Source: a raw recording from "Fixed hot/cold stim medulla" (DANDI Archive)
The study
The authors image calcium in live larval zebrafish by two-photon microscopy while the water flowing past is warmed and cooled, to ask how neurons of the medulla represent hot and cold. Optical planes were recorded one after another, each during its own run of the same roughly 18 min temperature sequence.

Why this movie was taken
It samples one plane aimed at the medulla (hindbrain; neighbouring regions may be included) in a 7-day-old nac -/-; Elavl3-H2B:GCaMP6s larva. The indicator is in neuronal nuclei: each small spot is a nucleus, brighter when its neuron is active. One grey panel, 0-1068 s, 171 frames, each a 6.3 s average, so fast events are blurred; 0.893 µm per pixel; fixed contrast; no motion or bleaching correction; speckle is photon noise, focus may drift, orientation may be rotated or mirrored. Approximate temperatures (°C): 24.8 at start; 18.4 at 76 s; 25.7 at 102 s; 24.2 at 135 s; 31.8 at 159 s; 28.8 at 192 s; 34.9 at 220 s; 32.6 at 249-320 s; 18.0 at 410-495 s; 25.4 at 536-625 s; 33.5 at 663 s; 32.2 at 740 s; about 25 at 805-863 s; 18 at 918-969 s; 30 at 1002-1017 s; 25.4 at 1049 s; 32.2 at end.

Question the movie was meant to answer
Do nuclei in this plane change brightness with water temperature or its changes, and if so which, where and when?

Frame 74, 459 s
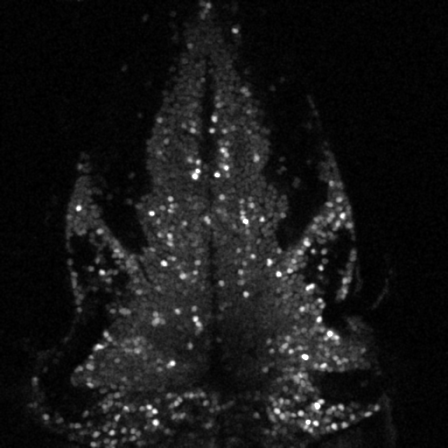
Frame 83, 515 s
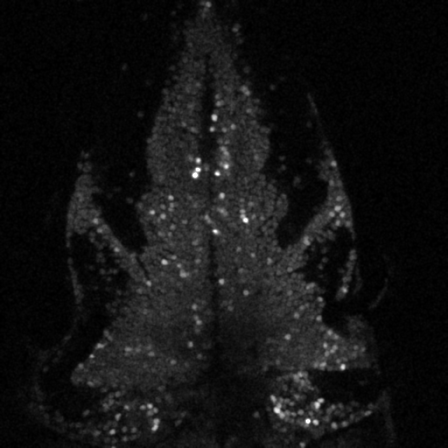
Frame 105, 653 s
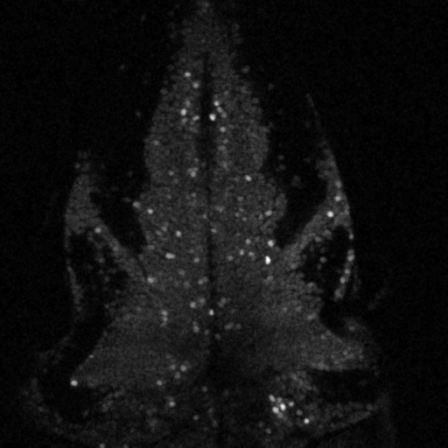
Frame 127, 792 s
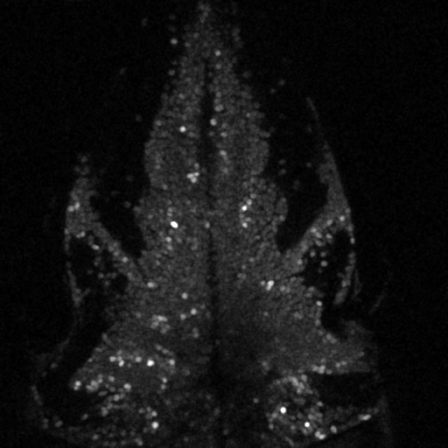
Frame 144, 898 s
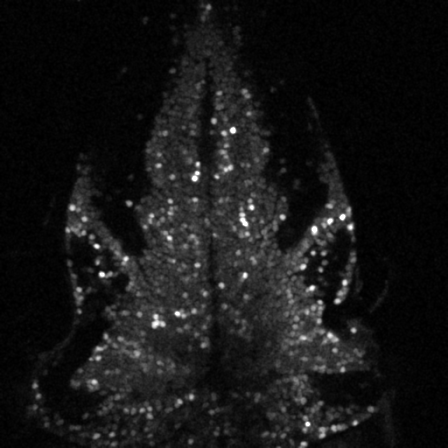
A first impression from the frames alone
A few rostral paramedian neurons turn on late in the cold, while most of the population adapts, and do so on both cold plateaus. Seen: during the long 18 °C plateau these cells are weak at 433 s, bright at 452-484 s and weaker at 515 s after rewarming starts. On the shorter plateau, cells at the matching site brighten from about 936-942 s and are still bright at 974-980 s. They are not prominent at the brief first cold point (69 s). Onset comes some 20-30 s after the water reaches 18 °C, when most neurons are fading. Inference: they may integrate cold over time or be released from inhibition by the adapting population, giving a duration signal that afferents which adapt cannot give. The two plateaus gave a similar delay, which makes spontaneous firing less likely. A slow plane shift is the main alternative.

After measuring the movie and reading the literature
Two hindbrain nuclei stay on in deep cold
Two touching nuclei beside the midline of a larval zebrafish hindbrain switched on around each of three cold points and stayed on while most cold-responsive nuclei faded, but whether they report how cold it is, how long it has been cold, or the fish's motor state cannot be decided.

Missing first: there is no tail recording, one run per plane, only three cold episodes and no varied cold duration, so cause cannot be tested. One test also went against my first reading: the fit does not separate cold level from time in cold.

As water cools, most cold-responsive nuclei brighten and then fade at 18 C; the mean over detected nuclei falls from 0.206 at 414 s to 0.061 at 489 s. Two touching nuclei left of the rostral midline do the reverse. They are nearly silent in warmth and reach dF/F 7.65 late on the long plateau and 7.16 on the short one. Both are on in 3 of 3 cold episodes.

The reader's timing fails. Half-rise comes 11 and 30 s after arrival on the long plateau but at arrival on the short one, where they start in water still above 18 C. At the first brief cold point they are dark at 69 s, the frame the reader saw, but seven times baseline at 81 s. A 20-30 s timer started at 18 C is therefore excluded for this pair. A threshold near 19.5 C fits (R2 0.925), but requiring 5-30 s below 20-22 C fits as well (0.929-0.941).

They also burst at 860-885 s in 25-23 C water, with 12 left against 4 right local nuclei, though 30 left and 36 right over the plane. A cold-favoured motor or state signal remains a serious rival.

Could processing have made it? Averaging to 6.3 s limits onset precision, and slow nuclear indicator plus heat transfer can add lag, but neither makes a tenfold change. Single-plane imaging without depth correction could hide focus shift: dark cooling frames match plateau 2 as well as bright plateau-1 frames do (0.73, 0.71), which argues against it, but no dark frame matches plateau 2 as well as plateau 2 matches itself. Clipping is negligible.

The pair is not unique. In six movies from three fish, 135 of 4,052 nuclei pass a loose late-on-both-plateaus test, 39 of 842 here against 12.1 by permutation; warm decoy windows give up to 21, so the loose count is inflated. Requiring warm silence leaves 35, and 20 of these also rise at the first cold point. Neighbouring planes share a fish and perhaps nuclei, and neither shows the pair on both plateaus.

No source paper was found. The nearest paper opened, PMC10624821, describes adapting and non-adapting cold channels in flies. What is left is a candidate sustained cold class in fish hindbrain, worth testing with varied cold durations and tail recording.

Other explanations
1. Brain or motor state in a left rostral group, favoured by cold (about 27%). For: local left box 2.19 versus right 1.49 at 81 s, and 1.84 versus 1.05 at 866 s; 12 left versus 4 right local nuclei rise at 866 s, although over the whole plane it was 30 left, 36 right. Nearby z10 (329,199) and z12 (323,180) fire on plateau 2 but hardly on plateau 1. No tail recording. Against a simple ARTR oscillator: the left and right boxes correlate at +0.76, and steady 50-80 s holds outlast the roughly 0.1 per s cold flip rate in PMC10171858. 
2. Cold-duration integration or release from inhibition (about 15%, raised). A 20-30 s timer started on reaching 18 C is contradicted by trough 1 and plateau 2. A timer started on crossing about 21-22 C is not excluded. Release from inhibition was not tested and cannot be here. 
3. Focus drift or optical brightness (about 5%): tests mostly against it, see observation. 
4. Coincidence (about 3%).

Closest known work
PMC10624821 (opened, passages), nearest: it describes fly thermosensory projection neurons from fast-adapting ON/OFF cells to non-adapting TPN-IIs whose firing scales with absolute temperature in the cold range. Same: adapting and sustained cold channels side by side. Differs: identified fly cells; ours are unidentified fish nuclei. Left as new: candidate sustained cold nuclei in zebrafish hindbrain. 
PMC10171858 (opened, passages): zebrafish ARTR persistence is longer in colder water. Differs: spontaneous left-right alternation at set temperatures. 
PMC8154985 (opened): whole-brain zebrafish imaging; the passages found contain no cold-response result. 
PMC9358291 (opening only): fly larval cold neurons show a peak with fast cooling and a steady-state rate. 
PMC10166860 (opening only): persistent heading activity in zebrafish anterior hindbrain; possible identity, not tested.

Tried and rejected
Rejected: similar 20-30 s delay after reaching 18 C; cooling-rate tuning (R2 0.09); local glow; uniqueness (39 of 842 nuclei pass late-on-both). Withdrawn: my claim that the fit favours a threshold over duration. 
Nulls for the broader class: permuting plateau-2 labels gives mean 12.1 (99th percentile 19) against 39 observed; p is at most 0.0015 in all six movies. Weaknesses: this null tests only whether the two plateaus go together. Decoy windows in warm stretches gave 1, 2, 6 and 21 nuclei in main, and up to 11 in fish 85, so loose criteria also catch fluctuating or warm-driven cells. Time-rolled nulls had median 4 but maximum 173 when window edges fell on responses. The count shifted with detection and registration: 38, 35 (19), 39 (29). 
With warm silence also required, only 35 of 4,052 nuclei remain in six movies (10 of 842 here, including both of the pair); 20 of those 35 also rise at the first cold point. In fish 71, only 1 nucleus passes.

